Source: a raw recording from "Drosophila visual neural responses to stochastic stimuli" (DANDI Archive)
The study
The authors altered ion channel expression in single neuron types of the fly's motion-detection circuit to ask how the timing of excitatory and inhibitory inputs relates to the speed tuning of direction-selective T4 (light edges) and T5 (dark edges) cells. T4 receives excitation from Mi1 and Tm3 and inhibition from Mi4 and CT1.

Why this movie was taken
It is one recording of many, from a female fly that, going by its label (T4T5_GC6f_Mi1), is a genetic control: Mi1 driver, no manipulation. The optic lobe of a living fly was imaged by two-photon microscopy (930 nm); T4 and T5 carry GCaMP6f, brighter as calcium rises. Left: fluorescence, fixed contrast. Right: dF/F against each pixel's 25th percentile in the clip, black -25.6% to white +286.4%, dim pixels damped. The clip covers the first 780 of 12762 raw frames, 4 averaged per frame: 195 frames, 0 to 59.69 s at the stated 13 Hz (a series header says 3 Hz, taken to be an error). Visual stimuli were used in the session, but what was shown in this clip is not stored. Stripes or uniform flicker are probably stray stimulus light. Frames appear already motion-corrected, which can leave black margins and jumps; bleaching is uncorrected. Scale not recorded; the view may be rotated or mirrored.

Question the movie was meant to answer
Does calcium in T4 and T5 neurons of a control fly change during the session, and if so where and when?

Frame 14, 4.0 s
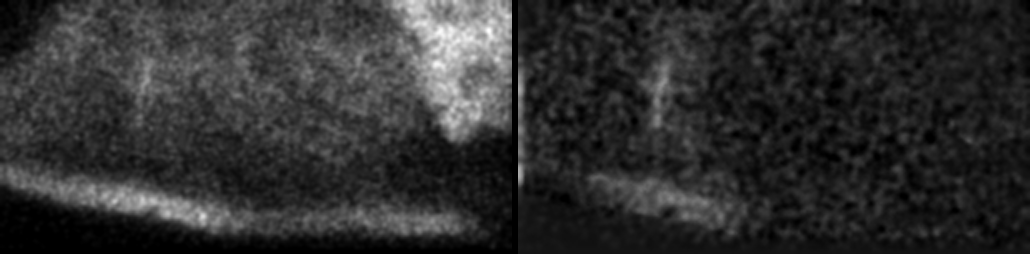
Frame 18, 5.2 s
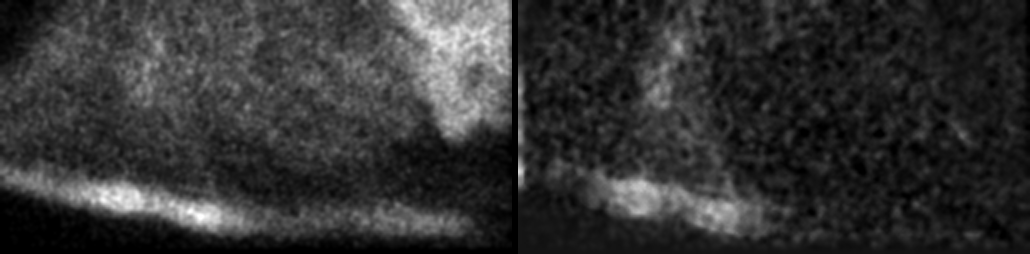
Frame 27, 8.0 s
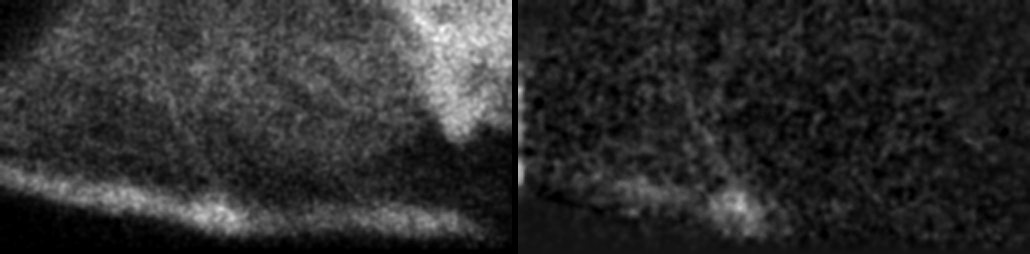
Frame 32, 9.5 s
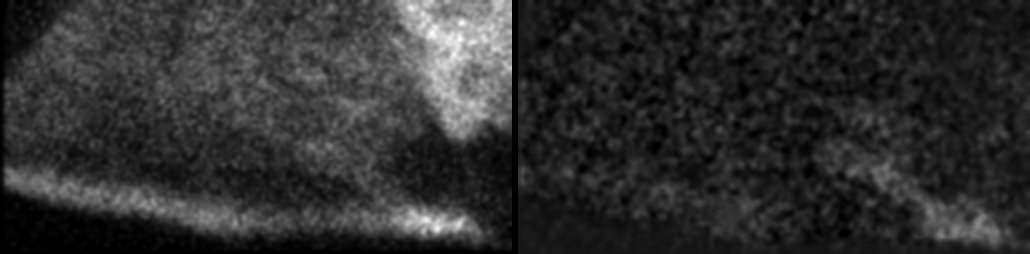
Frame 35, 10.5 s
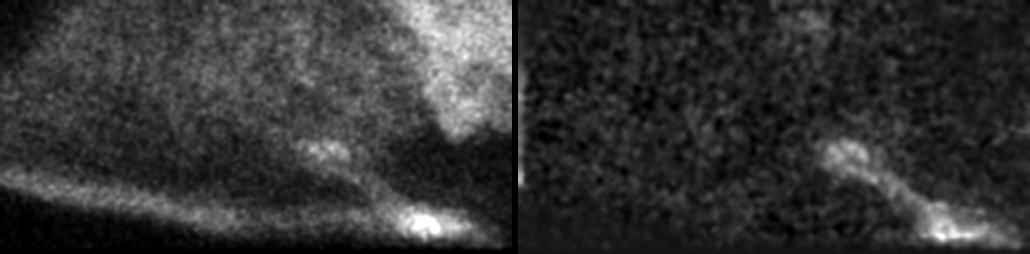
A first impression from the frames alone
Stationary dendritic responses recur at the same few band sites in different light phases. Seen: the first focus of 4 to 7 s lies at nearly the same place as the 37.2 s focus. The second focus of 5 to 8 s recurs at about 16.3 and 20.3 s. The thin-stretch site is active at 22 to 24 s and again at 35 to 36 s. These foci brighten and fade in place, unlike the travelling runs. Inference: a few column groups may be unusually excitable, repeatedly driven by fixed contrast, or spontaneously active. Uneven indicator or a thin band could also make some sites easier to detect.

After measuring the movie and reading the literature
Local calcium flashes outside the shared visual cycle
In one control fly, three clear patches of a band thought to hold motion-cell dendrites brightened and faded in place at times when the same band was silent in two similar flies under the same light cycle, but the patches do not demonstrably return to special sites or to the same cells.

The tests this claim most needs, a full-session event map set against the stimulus file and a record of eye movement, could not be run. The test that could be run came out mostly against it: when every event above a fixed threshold is counted, positions along the band are not reliably clustered (p = 0.14, 0.048, 0.24, 0.56 at four thresholds). The low value of 0.006 came from the foci the first reader had picked. Recurring hot spots are therefore not shown.

The foci themselves are real. They are 33-86 px wide, reach Z 9 to 40, drift by only a few px/s, and cannot come from residual shifts below 0.1 px. Of three sites, only C (23 and 36 s) repeats within error. B's three centres spread over 14 px, and A's second footprint is half as wide.

Sharing a place does not mean sharing cells. Throughout the first event the fibre at B carried 0.22-0.50 of the band's rise; at 16.3 s, at matched band amplitude, it carried 0.04-0.11. A's lobula plate strip was likewise missing at 37.4 s. Different subtypes, axons outside the plane, or a nonlinear dendrite-to-axon step would explain this; none is tested.

What remains interesting is timing. Stray light follows the same roughly 24 s cycle in three Mi1 controls, so they probably saw the same stimulus, though its content is unknown. Of nine events above Z 6 in this fly, four fall in the light-edge windows and one just after. Three, at 4-9, 16.3 and 23 s, fall outside and were large enough to have been seen in the sister bands, where added test foci of dF/F 0.77 or more were recovered in 60 of 60 trials and no real ones occurred. The weak 20.3 s focus has no such control. The sister bands are shorter in view, and may look at different parts of the eye.

I read these three as activity local to this fly: intrinsic, or driven by its own retinal saccades, known to excite fly motion neurons (PMC10103069). A fly-specific response to the stimulus is still possible, most of all at 23 s.

Data handling: averaging four frames (0.31 s) cannot make a fast sweep last 1.2 s or more, but could for the two-frame 20.3 s event. The single plane can hide axons. The one-minute excerpt holds too few cycles and events to judge recurrence. The 25th-percentile baseline and dim band inflate dF/F at C by about 1.4.

The source paper could not be read. This is one fly and one minute.

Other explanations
Own eye movement over fixed contrast (about 30%, part of the above): retinal saccades occur spontaneously and excite lobula plate cells (PMC10103069). Against: the largest off-cycle event is in the dark phase and lasts about 5 s. No eye record.
Fly-specific response to the same stimulus, including a different view or receptive-field range (about 30%; most plausible at 23 s, near light-off): the sister bands are shorter in view and may serve other parts of the eye. Against: no focus at 4-9, 16.3 or 23 s returns one cycle later, and the kymograph correlates only 0.08-0.15 with itself at 22.8-24 s; but fewer than two and a half cycles were filmed.
Chance sharing of positions (about 60%): p 0.05-0.56.
Dim-band detectability (about 15% for C, under 5% for A, B): C lies where F0 is about 270-300 against 400-430, inflating dF/F by about 1.4; raw rises there are still 180-195 units.
Tissue condition of this fly (about 15%): untestable.
Motion, focus, saturation, stray light (under 5%): small shifts, local foci, slow uniform stray light.

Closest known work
Nearest opened: PMC10103069 (opened in passages): spontaneous retinal saccades shift receptive fields and excite lobula plate cells. Same: motion-pathway activity without stimulus motion. Differs: wide-field cells, electrophysiology. Left as new, if it holds: local foci in a presumed T4 dendrite band, off the shared cycle, 3 of 9 events in one fly.
PMC5582866 (opened in passages): local receptive fields and edge responses of T4/T5. Same: local activation, ON-edge preference. Differs: evoked; the passages returned describe no spontaneous foci.
PMC13211874 (opened in passages): ON/OFF edges used to select T4/T5 terminals. Same: edge probe. Differs: averaged terminals.
PMC12488493, PMC8769539: abstracts only; population tuning and structure, not excitability.

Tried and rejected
Recurrent hot spots: unselected clustering p 0.14, 0.048, 0.24, 0.56 at four thresholds. Exact repeats: B centres and A footprints differ. Sister flies too noisy to show foci: rejected for dF/F 0.77 and above (60 of 60 recovered), not for 0.5. Weak fibre signal merely below detection at 16.3 s: rejected by matched amplitude. Motion, saturation, uniform stray light. Strict phase-locking (few cycles). Foci as slow parts of runs: drift -3 to +6 px/s, though 35, 36 and 37.4 s foci follow in sequence after the light rise. Could not be run: stimulus file, full-session map, eye or behaviour record, other planes. Literature: four searches found no report of such foci; one more was refused.

